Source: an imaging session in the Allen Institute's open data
# A steady conditioned neuron in a shifting motor cortex circuit

For ten minutes, one neuron in a mouse's motor cortex controlled a water spout, and it brought the spout within reach on 43 of 45 trials. That looks like mastery, yet the neuron hardly changed. It fired large bursts about eight times a minute, much as it did with no task at all, and the bursts did not grow when the task was twice made harder.

The larger changes were in its neighbours, which had no control over the reward. Five of them rose and fell together at rest, were only weakly coupled in the first minutes of the task, and drew together as the session went on and the mouse licked less. A few other cells built up or faded away within minutes. The session shows how much the activity in a patch of cortex can shift underneath a nearly perfect score.

## The circuit and the task

Layer 2/3 of motor cortex is a network of interconnected excitatory pyramidal cells and inhibitory interneurons. It combines input from sensory cortex, frontal cortex and thalamus, and it drives the deeper layers that send commands out of the cortex. In a brain-computer interface, the experimenter makes reward depend on one chosen cell, the conditioned neuron, so the activity that matters for success is known exactly.

In published work with this task, mice raised the conditioned neuron's average response about 2.2-fold within 40 trials, while most surrounding cells changed little (Daie and colleagues, 2026, preprint). The conditioned neurons in that study were chosen to be only weakly tuned to the start of a trial, so that their activity had to change for reward to be reliable.

Here the animal was a head-fixed, five-month-old female whose excitatory neurons carried the slow calcium indicator GCaMP6s. Twenty-two hand-picked cells were imaged about 19 times a second, 150 µm deep in primary motor cortex, in a field of view noted as new. Seventeen were clearly active and five nearly silent. Activity is given as ΔF/F, the rise in fluorescence relative to baseline, so that 1 means a doubling.

Each trial began with the spout withdrawing and a tone sounding. Fluorescence in the conditioned neuron then drove the spout forward, with a delay of about 0.4 s. If the spout covered 6 mm within 10 s, a lick released water. After a reward, the task waited for the neuron's fluorescence to return to near baseline, and the next trial began about 2 s later. The gain, meaning spout speed per unit of fluorescence, was cut to 46% of its starting value at trial 16 and to 31% at trial 34. These cuts divide the session into an early, a middle and a late block.

Two recordings without the task, lasting 92 and 74 s, are called rest below. Whether they came before or after the task is not recorded, nor is whether the mouse was still. All measurements come from this one session, and the mechanisms offered are interpretations.

## An ensemble that is tight at rest and loose early in the task

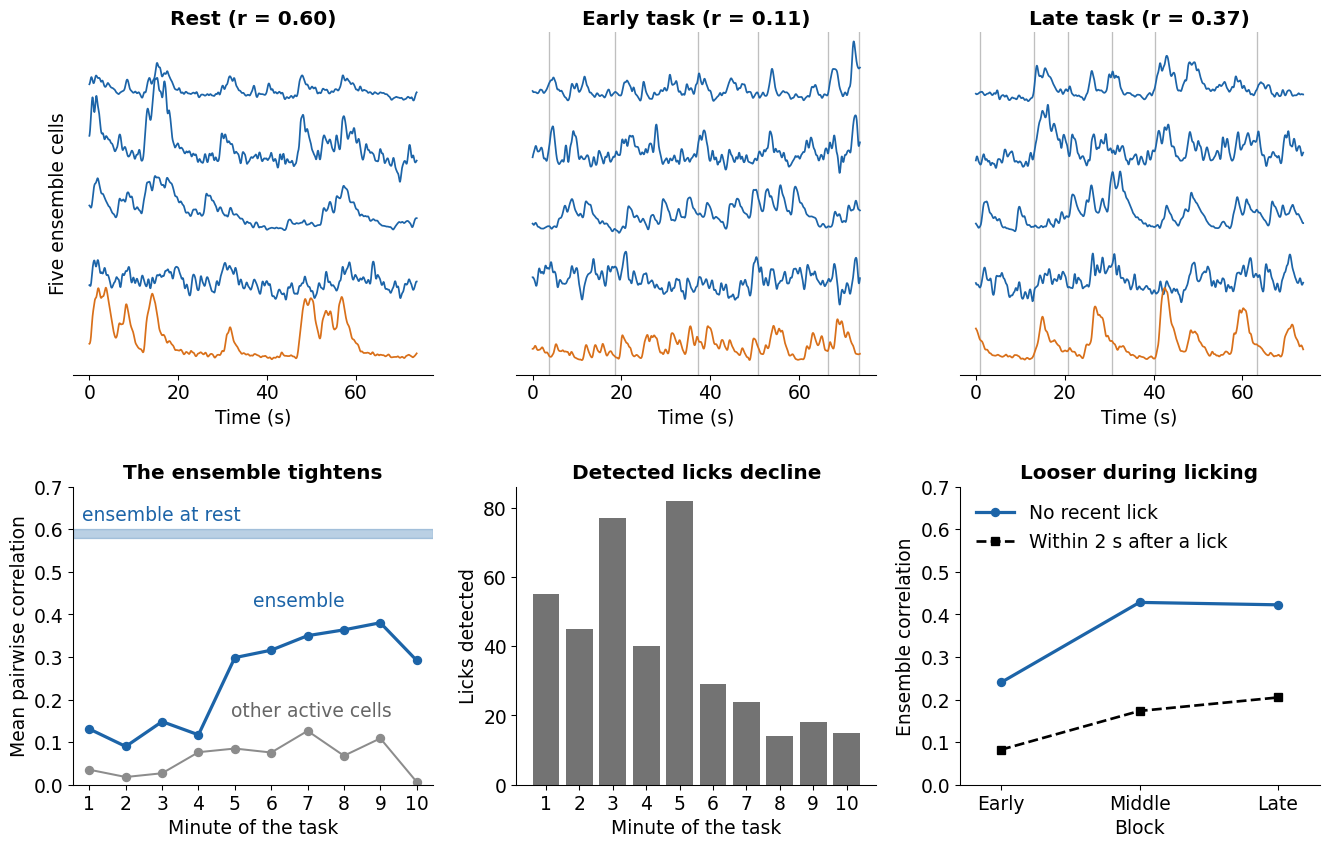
At rest, five cells shared surges of activity lasting several seconds (top left). They were the most strongly correlated group of five in the first rest recording, with a mean pairwise correlation of 0.58. In the second recording, which played no part in choosing them, the value was 0.60, where chance rarely exceeded 0.16. The other twelve active cells averaged about 0.05. The five were not duplicates of one cell, since their frame-to-frame noise was unrelated. The conditioned neuron was only loosely attached to them, with correlations of 0.06 to 0.43.

In the early block of the task, the correlation within this ensemble was only 0.12. The cells were still active, but only two of the ten pairs remained clearly coupled (top middle; grey lines mark trial starts). The correlation rose to 0.29 in the middle block and 0.37 in the late block. These values leave out the final trial, when nearly all cells fell silent together. The other active cells drifted the same way but stayed weakly coupled, going from about 0.04 to 0.09 once slow trends were set aside. Meanwhile, detected licks fell from 56 to 40 to 21 per minute. The sensor probably missed many, since a third of rewards registered only one contact in the first 2 s.

With slow drift and the average responses to task events removed, the ensemble's correlation still rose from 0.16 to 0.37. With measured brain motion and shared background fluorescence removed, it rose from 0.09 to 0.36, against 0.45 and 0.54 at rest. The cells' fluctuations were about the same size early and late, so they had not simply become easier to measure.

Licking accounted for part of the change. In every block the ensemble was at most half as correlated just after a lick as at other times (lower right), and the decline in licking explains about a third of the tightening. Even without a recent lick, however, the correlation rose from 0.24 to 0.42.

The rest may be a change of state. Across the mouse cortex, including its somatomotor regions, task engagement suppresses slow shared fluctuations, and rewards have a lasting desynchronising effect (Jacobs and colleagues, 2020). An eager mouse may hold these five cells apart, and their common input may regain control as its interest wanes. One detail fits poorly: the correlation seemed to step up in minute five, when licking was at its peak, although single minutes are noisy. That was soon after the first cut in gain, so a response to the harder task is also possible. Time, water drunk and difficulty all increased together and cannot be separated here.

## The conditioned neuron did not turn itself up

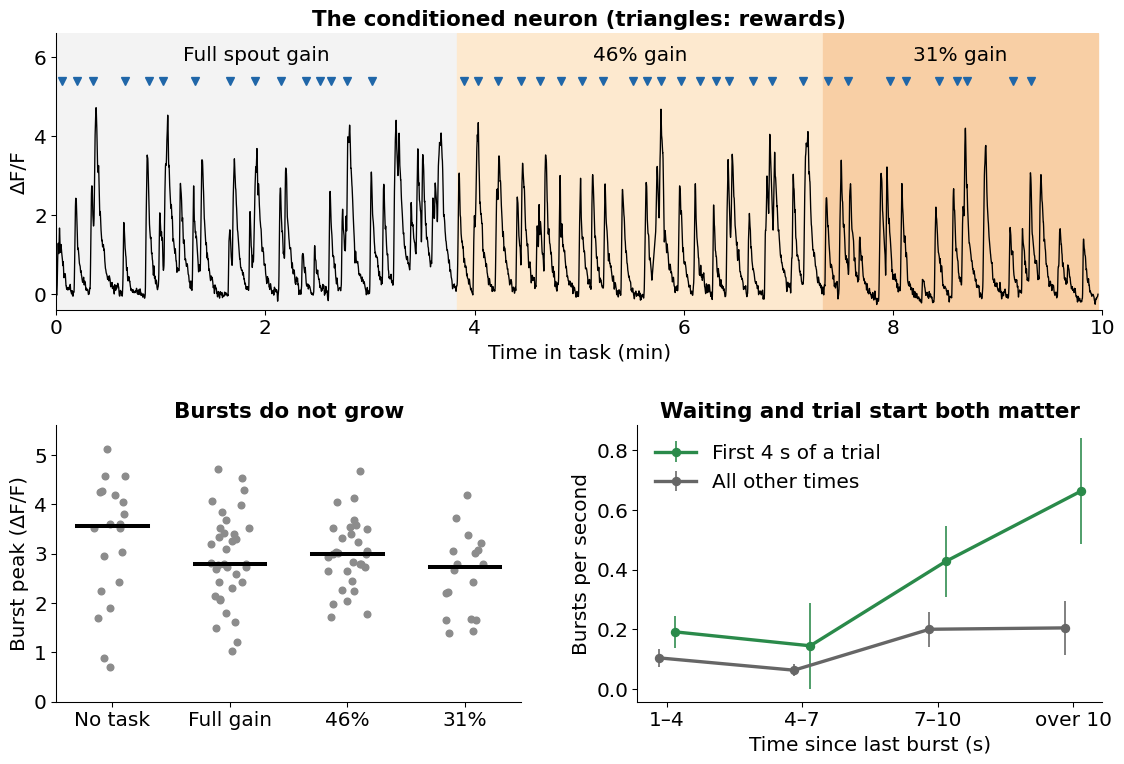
The conditioned neuron produced large, discrete calcium events, presumably bursts of spikes. They rose in about 0.8 s and decayed with a time constant of 2.2 s. There were 83 during the task, and a single one was enough for 37 of the 43 spout arrivals.

Cutting the gain did not enlarge them. Median burst peaks were 2.8, 3.0 and 2.7 ΔF/F in the three blocks, and 3.6 at rest. Late bursts were between 0.67 and 1.12 times the size of early ones (95% interval), which rules out anything near a doubling. Bursts did not become more frequent either. They came 9.1, 8.6 and 6.8 times a minute, against about 7 at rest. Average activity in the first 4 s of a trial was flat too, at 1.1, 1.2 and 1.1 ΔF/F. The spout simply took longer to arrive, a median of 1.3 s in the early block and about 2.7 s afterwards. Both failures came at the lowest gain.

Resting activity was nearly good enough by itself. Passed through the same rule from arbitrary starting moments, it would have delivered the spout in time on 95%, 85% and 80% of trials at the three gains. The real figures were 100%, 100% and 83%.

The neuron was therefore under little pressure to change. Learning from reward needs some patterns of activity to pay better than others, and here almost any ordinary burst paid. This may explain the difference from the published average, although one session need not follow an average, and the mouse may have lost interest before the task became demanding.

## Its bursts depend on the last burst and on the trial

The neuron's timing did carry structure (lower right in the figure above). Outside the opening seconds of a trial, it burst at only 0.06 per second when its previous burst was 4 to 7 s old. After 7 s the rate was about 0.20 per second. The cell behaved as though it needed several seconds to recover, although quick repeat bursts within 4 s also occurred. Slow adaptation in the cell or its inputs could produce this pattern. But the 20 or so bursts at rest showed no such lull, so it could equally come from something the mouse repeats every several seconds during the task.

Such a cycle can imitate a response to the cue. The task waits for the neuron to go quiet, so trials tend to begin just as the next burst is becoming likely. But the trial added something of its own. At the same time since the last burst, the odds of bursting were about 2.6 times higher in the first 4 s of a trial than at other times (p < 0.001). Evidence for an effect within the first second alone was less secure. On the 31 trials that began after at least 4.5 s without a burst, the next one came after a median of 1.2 s. The cell's intervals alone predicted 2.2 s (p = 0.02).

That latency shortened from 2.1 to 1.3 to 0.9 s across the blocks. This is the best hint of learning in the session, but the trend across trials was well within chance (p = 0.37).

Because of the waiting rule, the same cell also set the pace of the task. On 17 of the 42 rewarded trials it burst again at or within 4 s after the reward, which stretched the median wait for the next trial from 5.7 to 11.2 s. One run of bursts held the task up for 49 s. Waiting for its signal to subside took 39% of the session, compared with 24% for driving the spout and 23% for fixed pauses. Much of that wait was probably the slow calcium signal fading after the spikes had stopped. The speed of one trial did not predict the speed of the next.

## Trial start recruits the resting ensemble

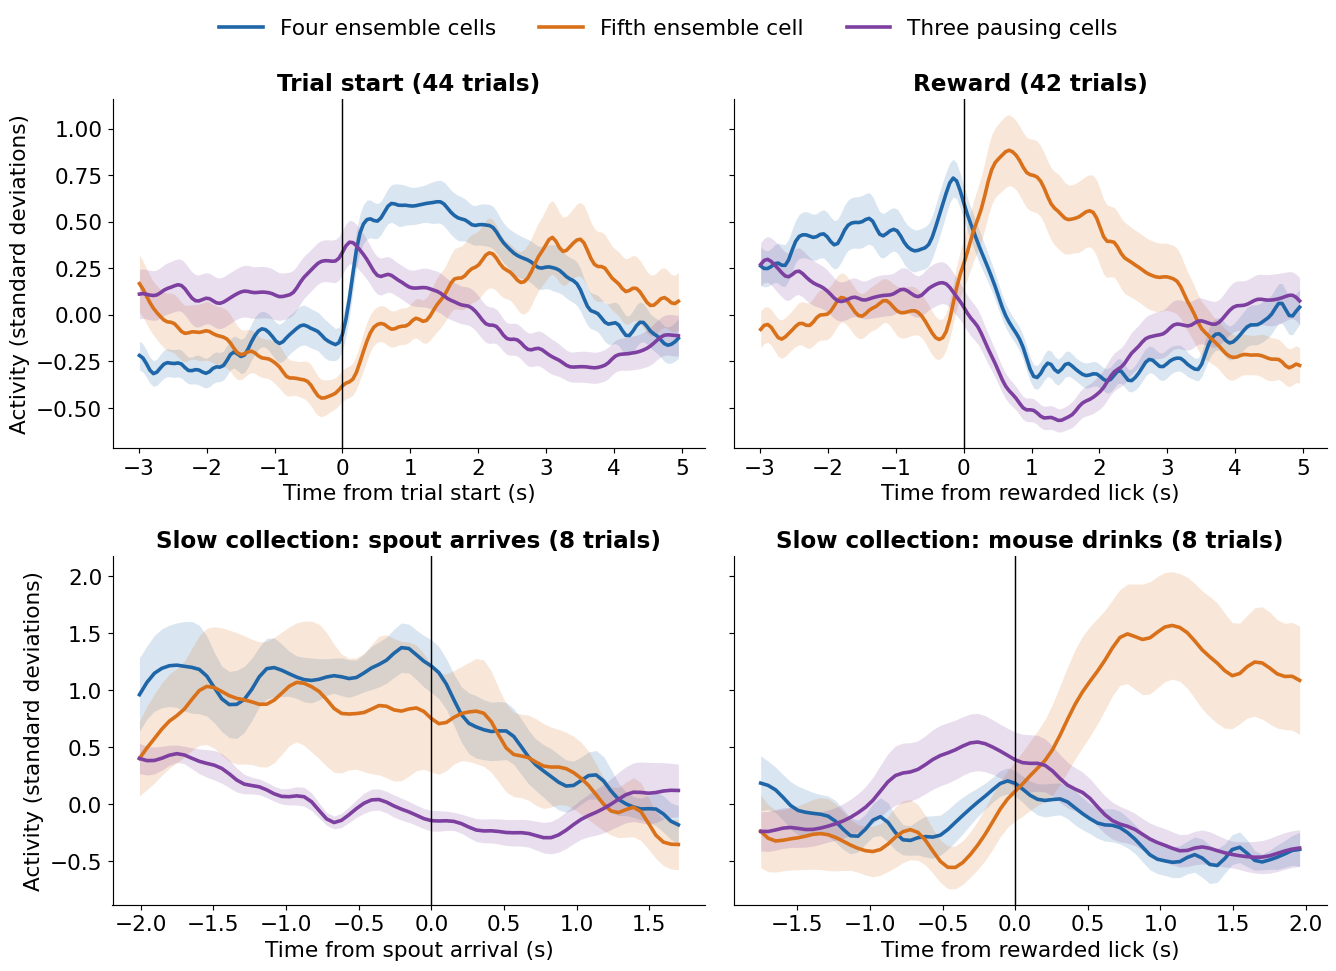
Eight of the 17 active cells increased their activity at trial start (p < 0.01 against shifted trial times), and none reliably decreased. Four of the five most reliable responders belonged to the resting ensemble, an overlap expected by chance about once in a hundred. These four (blue; shading shows standard errors) rose by 0.09 to 0.34 ΔF/F. As a group they rose on 40 of 44 trials, reaching half their response in about 0.2 s. The tone and the withdrawal of the spout were too close together to tell which drove them.

The trial thus called on a group that also existed without it. Shared input or mutual excitation could bind these cells in both conditions. A plausible guess is that they accompany a body movement or a jolt of alertness, which occurs spontaneously at rest and is provoked when the spout moves. Movement-related activity is known to be widespread in the mouse brain and especially strong in motor regions (Wang and colleagues, 2025).

The response did not habituate. It was 0.3 standard deviations in the early block and 0.9 and 0.7 in the later ones, and it did not depend reliably on the time since the last reward. The fifth member (orange) did not rise at trial start in the early block, but did in the later two. Its correlation with the other four went from −0.01 to 0.24 to 0.35, against about 0.57 at rest. This one cell supplied more than half of the ensemble's tightening.

It is tempting to see the ensemble as the input that triggers the conditioned neuron. Against this, the size of its response said nothing about how soon the spout would arrive (rank correlation 0.05).

## Half the active cells fall at reward, and the ensemble splits

The commonest response to reward was a fall in activity. Eight of the 17 active cells dropped and three rose. The eight lost 40 to 60% of their signal above baseline, reaching a trough 1.4 s after the rewarded lick, and their average fell after 40 of 42 rewards. With so slow an indicator, a fall this fast suggests that firing was sharply reduced.

Not every fall was a suppression. The four trial-start cells of the ensemble had been raised during the trial and returned to about their earlier level. Three highly active cells outside the ensemble, the pausing cells (purple), sank about 0.6 standard deviations below their level before the trial and recovered within 3 to 5 s.

Licking alone did not do this. At the start of 50 unrewarded lick bouts, the eight cells changed by +0.03 standard deviations, compared with −0.70 at reward. Nor was it a general dimming of the image. The nearly silent cells dipped by only 0.02 ΔF/F on average, and each of the eight kept more than half of its drop after allowing for motion and background.

The ensemble came apart at reward. Its four trial-start cells fell while the fifth rose by 0.4 ΔF/F. That cell also rose briefly, by about 0.3, at unrewarded licks, so it may follow the mouth more than the water. Cells that look interchangeable at rest probably receive partly different inputs.

On eight trials no lick was detected for 1.8 s or more after the spout arrived, which separated arrival from drinking (lower panels). The four ensemble cells fell on arrival in all eight trials, by 1.1 standard deviations, and by only a further 0.3 at the later drink. On average the fifth fell with them on arrival, but it then rose with drinking. The pausing cells had already declined during the approach and did not change on average at arrival. They climbed in the second before the lick, as they also did before unrewarded licks. On drinking they fell by 0.8 standard deviations, in all eight trials, although most of this undid the climb.

What looks like one reward response may thus be two events: one group stops when the approach is over, and another pauses when water is taken. Eight trials make this suggestive only, and the first fall could partly be the trial-start response running out. The pause could come from local inhibition, since several classes of interneuron in motor cortex respond to reward (Lee and colleagues, 2022). It could equally reflect a mouse that holds still to drink.

## A few cells wax and wane within minutes

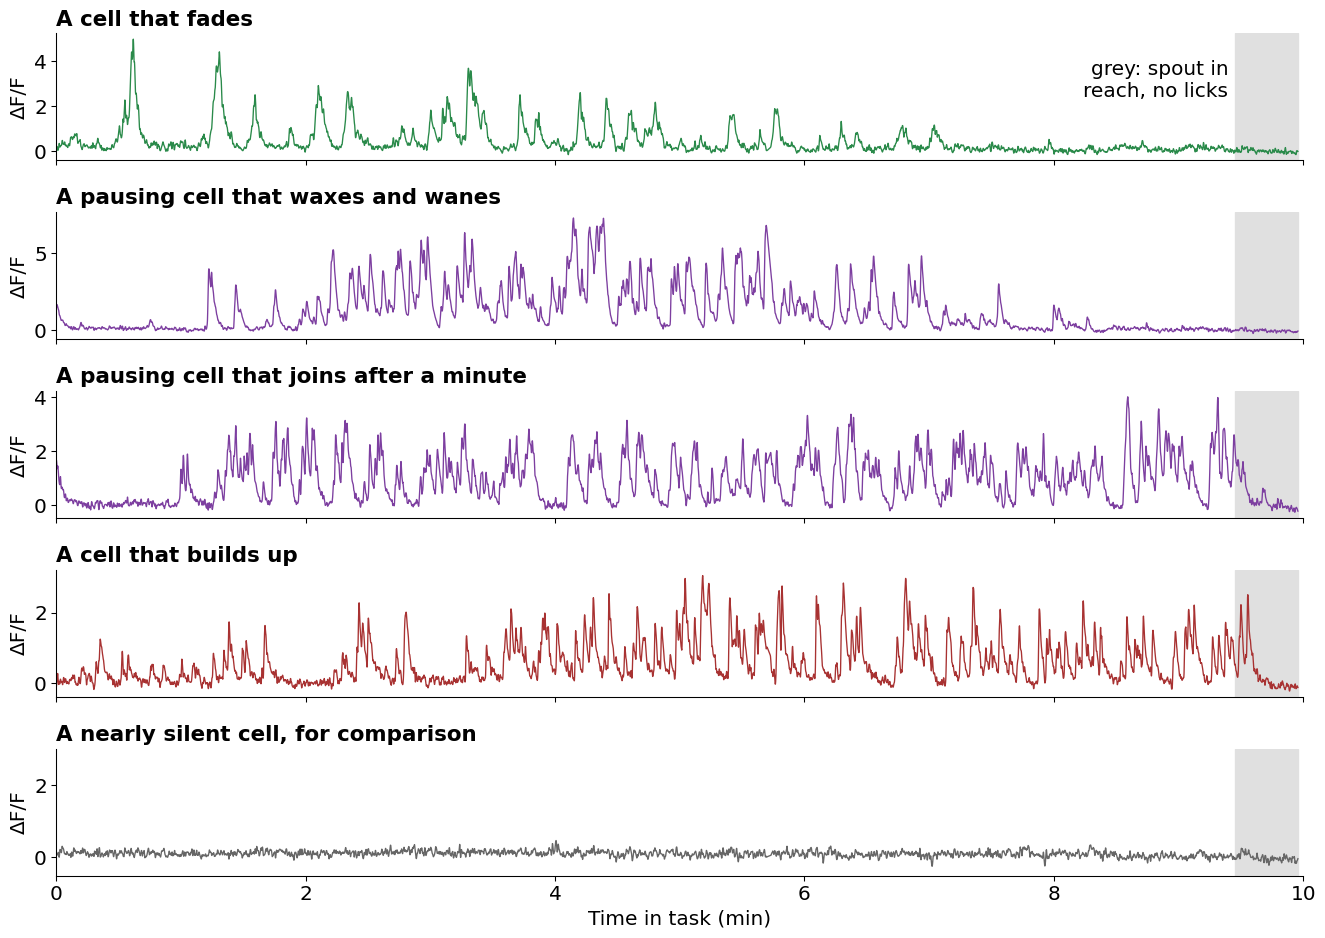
Between the early and late blocks, mean activity changed more than twofold in four of the 16 active neighbours. The figure shows the most striking courses. One cell's largest event shrank from 5.0 ΔF/F in the first minute to 0.4 in the tenth. A pausing cell averaged 0.2 in the first minute, 2.9 in the fifth and 0.2 again in the ninth. Both were fairly quiet at rest, so their intense activity belonged to a few minutes of the task. Another pausing cell, which was busy at rest, fell nearly silent for the first minute and then stayed active almost to the end. A fourth cell raised its mean from about 0.2 to 1.0 by minute six before easing to 0.6.

Bleaching cannot produce these opposing courses. The baseline brightness of the two cells that faded declined by 11% and 14%, close to the 10% typical of the field, which argues against their having drifted out of focus. The brain did shift by a few micrometres, so some contribution from drift remains possible.

The session ended with a broader change. On the last trial the conditioned neuron delivered the spout, but no lick was detected in the remaining 30 s. Over the final 20 s the active cells averaged 0.03 ΔF/F, compared with 0.51 before, making this the quietest stretch of the task. The nearly silent cells also dimmed, though by only 0.08. The conditioned neuron went on to burst twice more while the spout sat unused.

These slow changes may reflect shifts in posture, movement or motivation, with each cell following a different aspect of them. Fading novelty is another candidate, although the habituation to reward known in motor cortex pyramidal cells was measured over days (Lee and colleagues, 2022). Nothing here requires synaptic change. An observer who picked the right neighbour and the right five minutes would nonetheless have seen an impressive learning curve in a cell that earned nothing.

## What the session shows

In this mouse, success rested on bursts that the conditioned neuron also made without the task, with their timing shifted toward the opening seconds of each trial. Around it, five neighbours formed a stable group at rest, which trial start recruited and drinking split. Their correlation rose about threefold over ten minutes, partly because the mouse licked less.

The cells were few and hand-picked, so the fractions do not describe motor cortex at large. Body movement and pupil size were not available, which leaves declining engagement as an inference from licking. If that inference is right, a fresh and thirsty mouse should loosen the same ensemble again the next day, whatever the gain of the spout.

